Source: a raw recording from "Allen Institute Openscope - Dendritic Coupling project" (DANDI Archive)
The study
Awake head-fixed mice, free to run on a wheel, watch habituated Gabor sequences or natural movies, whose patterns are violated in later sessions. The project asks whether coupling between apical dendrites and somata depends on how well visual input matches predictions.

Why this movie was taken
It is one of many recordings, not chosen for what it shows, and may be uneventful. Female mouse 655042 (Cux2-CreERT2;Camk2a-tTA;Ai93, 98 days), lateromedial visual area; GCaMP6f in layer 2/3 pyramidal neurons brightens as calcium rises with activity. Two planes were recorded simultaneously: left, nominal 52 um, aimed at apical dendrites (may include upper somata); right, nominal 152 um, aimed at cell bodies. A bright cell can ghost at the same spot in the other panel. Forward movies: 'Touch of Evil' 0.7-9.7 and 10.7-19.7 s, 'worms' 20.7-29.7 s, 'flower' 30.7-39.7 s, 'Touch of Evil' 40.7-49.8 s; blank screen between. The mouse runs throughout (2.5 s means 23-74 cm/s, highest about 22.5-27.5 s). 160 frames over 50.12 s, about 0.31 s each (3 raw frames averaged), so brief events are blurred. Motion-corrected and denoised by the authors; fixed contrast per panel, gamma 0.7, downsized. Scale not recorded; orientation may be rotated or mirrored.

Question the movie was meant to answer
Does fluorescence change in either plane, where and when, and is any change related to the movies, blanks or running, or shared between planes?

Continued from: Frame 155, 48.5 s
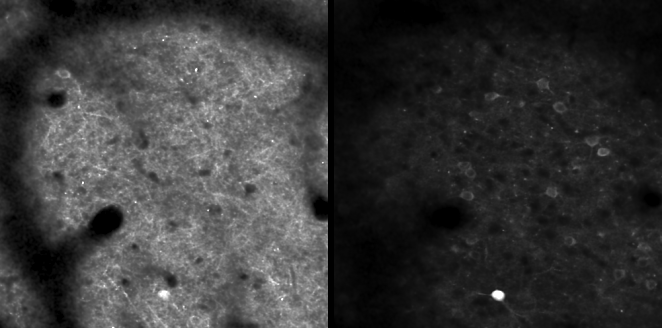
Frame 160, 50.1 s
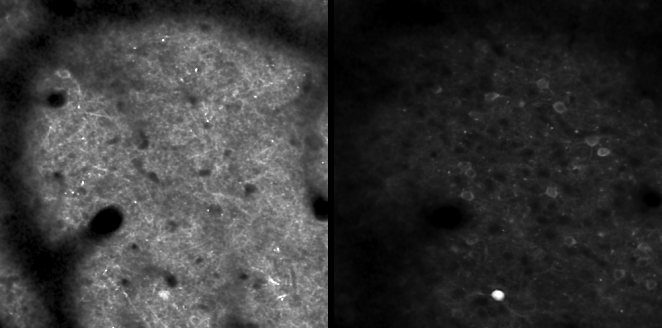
A new group of shallow dendritic segments takes in calcium together as the third showing ends. They lie across the tissue from the first bursting neuron's ghost, faintly bright since at least 48.5 s. They strengthen slightly at 49.5 s, surge at 49.8 s and have lost about half of that rise by 50.1 s. Their shared, brief surge suggests branches of one apical tuft, driven by a regenerative dendritic event or backpropagating spikes, although co-active neighbouring neurons remain possible. Nothing brightens at matching deep positions, so they are not ghosts, and no deep soma clearly joins; the parent may lie outside the plane. The rise seems to begin before the blank at 49.8 s, and no similar event was noted at either earlier clip ending, so an offset response is unlikely.

The scattered shallow puncta that brightened in step over several seconds up to about 29 s rise together again from about 48 s, which fits varicosities of one axon. Running is only moderate now, so fast running is not needed for their activity.

Meanwhile the first bursting neuron keeps clearing calcium, its deep dendrites and ghost fading without another burst. Most somata and the neuropil stay level, so activity remains sparse despite running.

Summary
Layer 2/3 pyramidal neurons combine apical and basal input into spikes, and GCaMP6f reports the calcium that follows in dendrites and somata. Activity here was sparse: a few cells and dendrites flashed while most somata stayed level. One intensely bright deep neuron burst strongly around 2.5, 30.6–30.9, 33.7–34.0, 41.0 and 45.4–45.7 s. A knobbly shallow dendrite and clumps beside its ghost, probably its apical tuft, joined the last four bursts but not the first. Another deep neuron burst once, at 25.8–26.8 s during "worms", and a scatter of shallow segments around it, probably its tuft, lit about 0.3–0.6 s after its soma. Thin branches usually cleared within about a second, while somata recovered more slowly.

Other activity followed the repeated clip, "Touch of Evil", in all three showings: two deep neurons about 0.6 s in; a putative tuft around the large penetrating vessel with two fine deep processes at 2.5–2.9 s; a soma-sized deep structure beyond that vessel at about 3.5–4 s; shallow puncta beside the small vessel at about 5.7–6 s; and one member of a close soma pair with a tissue-edge soma at about 6–6.6 s.

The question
This movie answers it partly. Fluorescence changes in both planes, in scattered cells and dendritic segments. Repeated timing makes image-driven activity likely for the elements above, though three showings are few. Clip onsets bring a faint, broad neuropil rise in both planes: 2–3% after 10.7 and 20.7 s, larger than any other fluctuation of this kind, about 1–2% after 0.7 and 40.7 s, close to background, and none for "flower". Focus or blood-volume changes could contribute. Blanks bring at most a 1–2% dip. Neuropil does not follow running speed; because the mouse runs throughout, running effects are poorly tested. Activity shared between planes, beyond ghosting, is clearest at 26.5–26.8 s around the "worms" neuron and at 30.9, 33.7, 41.0 and 45.4 s beside the bright neuron. Anatomical connection remains unproven, and order is resolved only for the "worms" neuron, where the soma came first.

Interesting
1. Coupling may vary within one cell. At 2.5 s the bright neuron's soma and deep dendrites lit strongly, at least as much as at 41.0 s, yet the knobbly dendrite and clumps stayed dark. Backpropagation or tuft input may have differed, or the branches may have another owner. The dissociation is fairly secure, ownership is not. A z-stack tracing the branches would decide. The cell may also be overloaded with indicator, so checking for nuclear indicator matters. In other work 1 of 7 mice of this genotype had epileptiform events (PMC5604087); no large field-wide jump appears here.

2. The vessel-side tuft repeats without an identified active soma, and one of its segments skipped the second showing. This could be branch-specific dendritic activity, or several neurons with unseen somata. Confidence is high for the repeat, low for decoupling. Tracing and imaging the parent soma would test it.

3. Neighbours differ: one of the close pair repeats with the clip and the other does not, and a compact deep structure under the dim cluster fires with the bright neuron at 41.0 and 45.4 s but without it at 38.5 s. Many repeats with shuffled clip segments would separate shared visual input from chance.

